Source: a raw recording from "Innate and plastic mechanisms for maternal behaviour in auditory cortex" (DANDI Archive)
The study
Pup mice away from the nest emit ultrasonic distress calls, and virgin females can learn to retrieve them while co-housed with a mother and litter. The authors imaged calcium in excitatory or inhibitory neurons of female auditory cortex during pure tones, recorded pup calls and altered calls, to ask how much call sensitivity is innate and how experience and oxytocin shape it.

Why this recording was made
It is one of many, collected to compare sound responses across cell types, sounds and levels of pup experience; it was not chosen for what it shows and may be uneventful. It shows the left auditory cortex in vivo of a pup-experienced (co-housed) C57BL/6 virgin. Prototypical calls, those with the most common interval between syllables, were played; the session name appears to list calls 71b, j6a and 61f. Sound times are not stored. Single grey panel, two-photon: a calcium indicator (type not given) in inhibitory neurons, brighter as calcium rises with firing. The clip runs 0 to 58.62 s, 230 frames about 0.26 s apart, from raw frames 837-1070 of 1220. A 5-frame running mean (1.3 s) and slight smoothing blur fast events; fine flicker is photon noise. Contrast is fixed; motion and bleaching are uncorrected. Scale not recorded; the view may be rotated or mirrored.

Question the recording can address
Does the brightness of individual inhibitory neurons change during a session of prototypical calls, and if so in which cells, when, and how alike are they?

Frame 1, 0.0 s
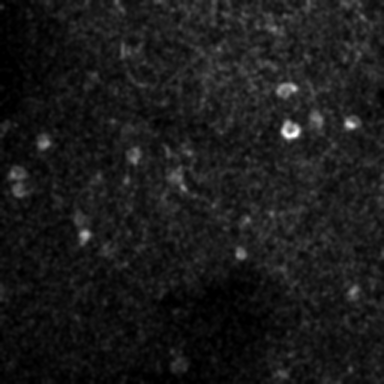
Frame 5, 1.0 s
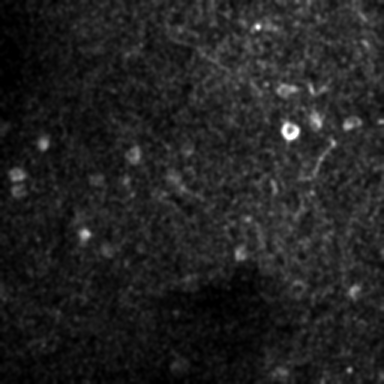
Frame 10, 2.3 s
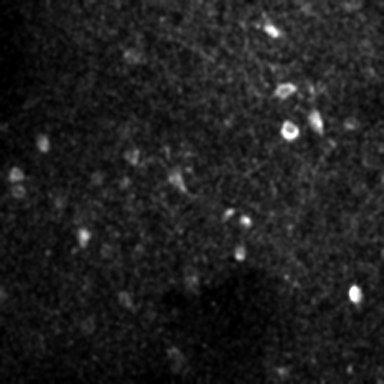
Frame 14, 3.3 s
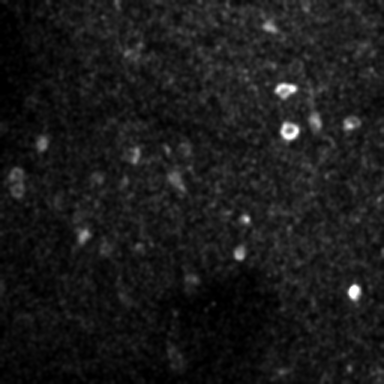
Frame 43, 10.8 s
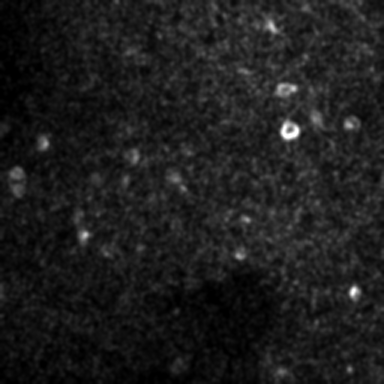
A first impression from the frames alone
Shared neuropil calcium follows a strong, weaker, absent sequence that repeats once over six roughly 10.2 s slots. Frames: the neuropil peaks near 1.5, 11.5, 32.3 and 42.2 s at about 50, 30, 55 and 40% above its usual level, and stays flat near 22 and 52.5 s. The size order also repeats, with the first response of each triplet larger than the second and the third missing. Inference: three calls in a fixed order, one of which fails to recruit inhibitory fibres, would give this, and the session name appears to list three calls. Even a most-typical call would then not reliably recruit inhibition. Adaptation followed by recovery, or chance over only two cycles, could give the same sequence.

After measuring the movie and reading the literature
Background inhibitory glow follows a repeating three-slot cycle
In one mouse hearing pup calls, the background glow of inhibitory nerve tissue flared in four of six regular 10-second slots and missed the third slot of both rounds, most simply because three sounds were played in a fixed order and one drove this patch of brain weakly; the sound times that would prove it are not stored.

The stimulus log is missing and only two cycles of a possible ten are in the clip, so no test here can show which sound did what. The available identity test failed: neither cell patterns nor response shapes separate the first slot from the second.

What is seen is firm. Light between the inhibitory cells flares in 4 of 6 slots, by 44, 34, 53 and 38%, and stays at its usual level in the third slot of both rounds. The missing slots survive four choices of baseline. The trace matches itself at 120 frames (r 0.87) and at no other comparable lag. Repeated frames are excluded by the fine grain, movement accounts for 12% of variance, and removing it leaves r at 0.83. A 5-frame average could not create the cycle.

What is weaker is also measured. The first response exceeds the second in 2 of 2 rounds, but by amounts within background variation, and not in the darkest area or left third in the first round. Of 16 cells, only 2 follow the two-of-three rule, none at a stricter threshold, so this is a shared signal rather than a rule of individual cells. Part of it is out-of-focus light. Movement was high just before one of the two missing slots.

The slots start at frames divisible by 40, which would fit 30 trials, and the session name lists three calls; a fixed order of three sounds is therefore the simplest inference. One other mouse supports it: with pitch-shifted calls its slots run 0.84, 0.22, 0.19, then 0.80, 0.21, 0.20, with the same anchor. There, however, no slot is empty. The other three call movies show no triplet, though one is dominated by motion and one may be too faint, and NV25 was noticed only after several movies were examined. Plain adaptation has no reason to reset at equal spacing unless acquisition paused.

The tone session of the same field also has effective and ineffective slots, so frequency preference or a quieter third sound is enough. The larger claim, that a typical pup call fails to recruit inhibition, is not established. Auditory cortex units answering only some ultrasonic calls are known in rats. The source paper could not be opened, and its record describes inhibitory call tuning only. This is a real, stimulus-locked-looking pattern in one field of one mouse, probably ordinary sound selectivity, with its cause untested.

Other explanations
1) Random order, chance or arousal gating, about 15%. For: two cycles, p 0.067 at best, a sizeable non-slot bump; image movement was greatest just before slot 3 (0.36 px per frame against a movie mean of 0.15), one of the two missing slots. Against: before slot 6 movement was low, 0.08; NV25 has the same alignment.
2) Adaptation recovering every third sound, about 8%. For: first larger than second in 2 of 2 cycles. Against: equal 10.24 s spacing; a hidden acquisition pause between triplets is not excluded.
3) Sound-evoked movement contributing to the shared signal (can coexist, about 20%). For: movement rises at +6 to 9 frames in 2 of 4 flaring slots; in the other 2 it begins at +3 to 5, with the flare, so I withdraw my earlier general statement that the signal precedes the shifts. Loud tones trigger whisking that depends on recent history. Against: motion terms explain 12% of variance and lag-120 r stays 0.83 after removing them.
4) Processing or excerpting artefact, about 2%. The 5-frame running mean widens flares and links frames up to 4 apart, but cannot make a 120-frame cycle. Looped frames are excluded: fine-grain correlation at lag 120 is 0.004, against 0.815 at lag 1. One fixed contrast; focus correlation -0.02. Excerpting does limit the evidence to two of a possible ten cycles.
5) Ordinary frequency tuning or a quieter third sound: a form of the best account, not separable. In the same field tone slots span -0.07 to 0.31.

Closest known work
Nearest opened: PMC4073926 (Carruthers 2013): rat auditory cortex units respond to only a subset of eight ultrasonic calls (on average 20% of calls for multiunits, 27% for single units). Same: selectivity among calls. Differs: spikes, adult rat calls, no labelled inhibitory tissue. PMC13326863 (2026, opened): tones trigger whisking dependent on recent history; basis of a rival. PMC11538960 (opened): L2/3 calcium responses to call syllables, mostly one-stimulus-selective cells, developing mice. PMC5830453 (opened): passages on heterogeneous natural-sound responses, pseudo-random calls. PMC8387235 (opened): cites the source, no relevant playback detail. PMC13321355 (opened): review of maternal plasticity in its introduction, no such cycle. Abstract only: PMC6338468, interneuron neuropil reports collective activity, striatum. Source PMC7677212: not openable. Left as new: only that off-cell light in an inhibitory-labelled field of one mouse shows the two-of-three pattern.

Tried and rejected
Motion or focus as cause: rejected. Looped or spliced repeat: rejected. Call identity from cell patterns or waveforms: failed to discriminate. Same triplet in the mouse's other call session: not found. Cells as independent support: mostly failed, 2 of 16; my earlier 'several cells' is withdrawn. Consistent suppression in slots 2 and 5: 2 of 16 cells at z -1, 0 of 16 at z -2. Running-mean deconvolution for onsets: model-dependent, not used. Three cell positions in a check were misplaced and are not used.

